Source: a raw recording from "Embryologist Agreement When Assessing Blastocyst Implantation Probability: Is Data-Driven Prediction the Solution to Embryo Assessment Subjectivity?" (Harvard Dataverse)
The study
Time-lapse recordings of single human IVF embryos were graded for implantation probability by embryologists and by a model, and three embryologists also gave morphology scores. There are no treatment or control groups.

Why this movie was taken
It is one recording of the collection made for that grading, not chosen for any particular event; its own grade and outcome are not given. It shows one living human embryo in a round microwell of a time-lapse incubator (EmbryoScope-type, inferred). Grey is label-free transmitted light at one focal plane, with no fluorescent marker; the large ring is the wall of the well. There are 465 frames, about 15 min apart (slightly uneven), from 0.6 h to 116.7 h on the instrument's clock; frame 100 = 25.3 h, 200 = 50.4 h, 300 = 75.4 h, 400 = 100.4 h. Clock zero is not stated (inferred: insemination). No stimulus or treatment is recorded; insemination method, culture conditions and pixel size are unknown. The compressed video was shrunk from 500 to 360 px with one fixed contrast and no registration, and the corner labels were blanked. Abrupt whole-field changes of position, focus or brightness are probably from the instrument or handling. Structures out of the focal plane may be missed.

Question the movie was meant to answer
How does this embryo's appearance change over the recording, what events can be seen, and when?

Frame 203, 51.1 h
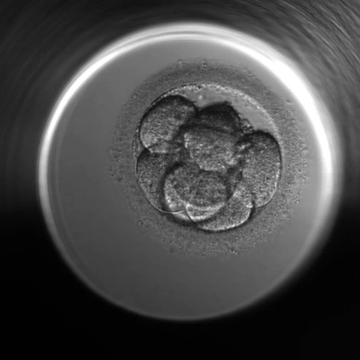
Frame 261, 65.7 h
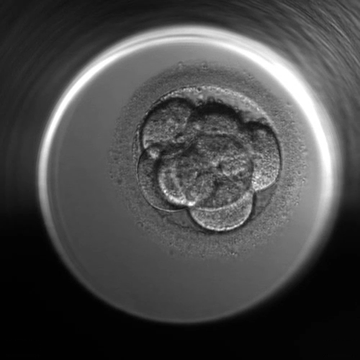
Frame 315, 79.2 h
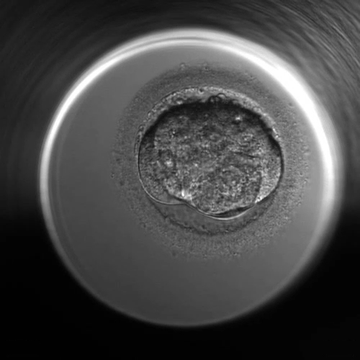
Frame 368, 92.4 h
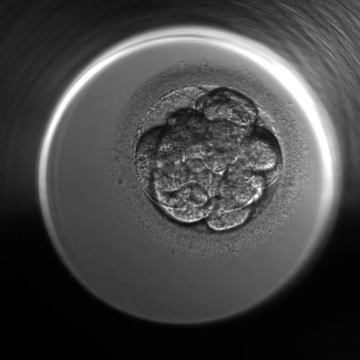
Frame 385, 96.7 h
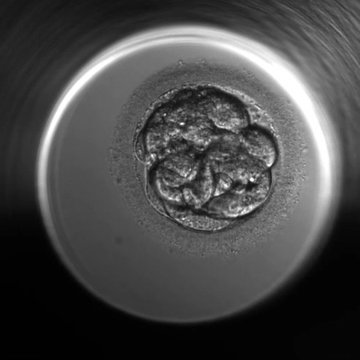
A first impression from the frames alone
One blastomere may sit out the fourth and fifth cleavage rounds, stay outside compaction, and join the outer layer late. Frames: a large smooth-edged outer cell is traceable in the same place from the eight-cell stage (about 50 h) through 70 and 73 h while neighbours divide. It remains a broad crescent outside the compacted mass at 76.7-80 h and a large arc at 92.4-93.4 h. By 96.7 h only a small lobe is seen there, and at 103.9 h the left wall is flush. No division of it is visible. Established knowledge: cells excluded from compaction are often slow or chromosomally abnormal and may be left in the perivitelline space. Inference: this cell could have skipped one or two cycles (roughly 40 h), stayed non-adherent, then divided or flattened into presumptive trophectoderm instead of being discarded. The earlier notes treat the bulging cell as a late joiner but do not link it to a missed division. Overlap makes identity across decompaction uncertain.

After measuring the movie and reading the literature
Outer blastomere probably divides late; skipped rounds unproven
One outer cell in one human embryo showed no visible division for about 22 hours, and probably for 28, while at least one neighbour divided, but a two-hour blind spot and loss of its identity later mean that skipped divisions and late rescue are not shown.

The first reader proposed that one outer blastomere missed its fourth and fifth cleavages, stayed out of compaction and later joined the outer layer. The deciding tests cannot be run here: there is one focal plane, no nuclear signal, and the cell's inner side is covered. The evidence is one cell in one embryo.

The cell, L, appears at the left rim at about 49 h. In an unwrapped view of the zona rim its contact is steady to 71.7 h and is found again from 73.9 to 77.9 h. Between these, a dividing neighbour hides most of it and the whole embryo shifts. So 22 h without a visible division is seen; 28 h depends on matching across a two-hour blind spot. At least one of the seven other cells, directly in front of L, clearly divides at 72.2 h, and two or three others probably do. The shown lag behind that neighbour is only about 5 h.

Size does not settle it. The fitted diameter falls by about 4% across the gap in one fit and 9% in another, against 21% for volume halving of a sphere; L is flattened, so a hidden division is not excluded.

Compaction is mixed. The dark internal border is strong to frame 304, fades by 312 and stays weak to 340, as if L were drawn in about 1.5-2.5 h late. But the notch below L persists to about frame 334, and the border measure is also low at frames 372-376, when a separate lobe is plain. L was probably partly incorporated; neither full joining nor full exclusion is shown.

At about 85-88 h the whole embryo decompacts, and another lobe sweeps across the left rim. The arc at 93 h is about 25% wider than before and becomes two crossing outlines at 94.7-96.4 h: a division, or two overlapping cells parting. Identity from 77 to 93 h is lost.

Could the imaging have made this? Partly. A single-plane projection can hide a division along the optical axis and can merge two cells into one arc. Registration shifts were at most 4 px, too small to matter. Choosing still frames made the crescents look like one continuous cell.

In two of three other embryos a protruding cell later lay flush with the mass, by eye. Decompaction with reintegration was scored in 59.8% of 281 human morulae (PMC9883889), and late dividers rarely enter the inner cell mass (PMC7571684). A late-dividing, partly incorporated cell in common decompaction is about 60% likely; a hidden division 22%; the first reader's version 12%. The source paper was not available, and the record does not mention this.

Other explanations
1. L divided unseen at about 72-74 h, under the dividing neighbour or along the optical axis; about 22%. For: 8 blind frames, whole-embryo shift, 9% fall in diameter in one of two fits. Against: only 4% in the other, one continuous outline on both sides of the gap.
2. First reader's version: one undivided, largely excluded cell from 49 to about 93 h that then divides or flattens into the outer layer; about 12%. For: crescent at a similar angle at 77 and 93 h, a persistent outer notch to about frame 334, two outlines at 94.7-96.4 h. Against: internal edge weak for about 8 h, rim covered by another lobe at about 85-88 h, arc about 25% wider at 93 h.
3. L stays outside and the internal edge is lost only through focus or overlap, with no claim about skipped divisions; about 6%. For: low dip also at 372-376, when the lobe is separate. Against: the whole mass loses cell borders at the same time.

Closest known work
PMC9883889 (opened) is nearest: time-lapse of human compaction, 281 morulae; defines excluded and extruded blastomeres, and decompaction followed by 'reintegration of these blastomere(s) into the morula' in 59.8%, of which 28.5% were associated with further cell division. Same: peripheral cell, decompaction, reintegration. Different: no single cell is followed through a missed cleavage. Left as new: only the unproven link between one cell's late division and its late joining.
PMC7571684 (opened): refractile bodies as markers in human time-lapse; blastomeres dividing 5th to 8th in the fourth division contributed to the inner cell mass in 0-5.3%, against 27-35% for the first four. Same: a late divider is expected to end outside the inner cell mass. Different: order of division, not a skipped round.
Lagalla et al. (not opened; described in PMC9883889): excluded or extruded cells of 18 embryos were often aneuploid or degraded. Different: those cells are lost, not joined.
PMC10772106, PMC13124717 (abstracts only): compaction completeness and outcome.

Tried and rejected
Automatic ridge tracking over frames 203-334 was unreliable overall, because the path jumped to the neighbour's edge; its well-fitted frames are nevertheless reported because they go against my reading. Frame 374 (155 px, residual 1.3 px) was discarded as a bad fit. Area halving could not be measured because L's inner side is covered. Nuclear counting failed: no clear nucleus at this focus. A full count of which of the 7 other blastomeres divide before compaction was not made. My earlier statements that L's curvature does not fall and that exclusion from compaction is wrong were too strong and are withdrawn.

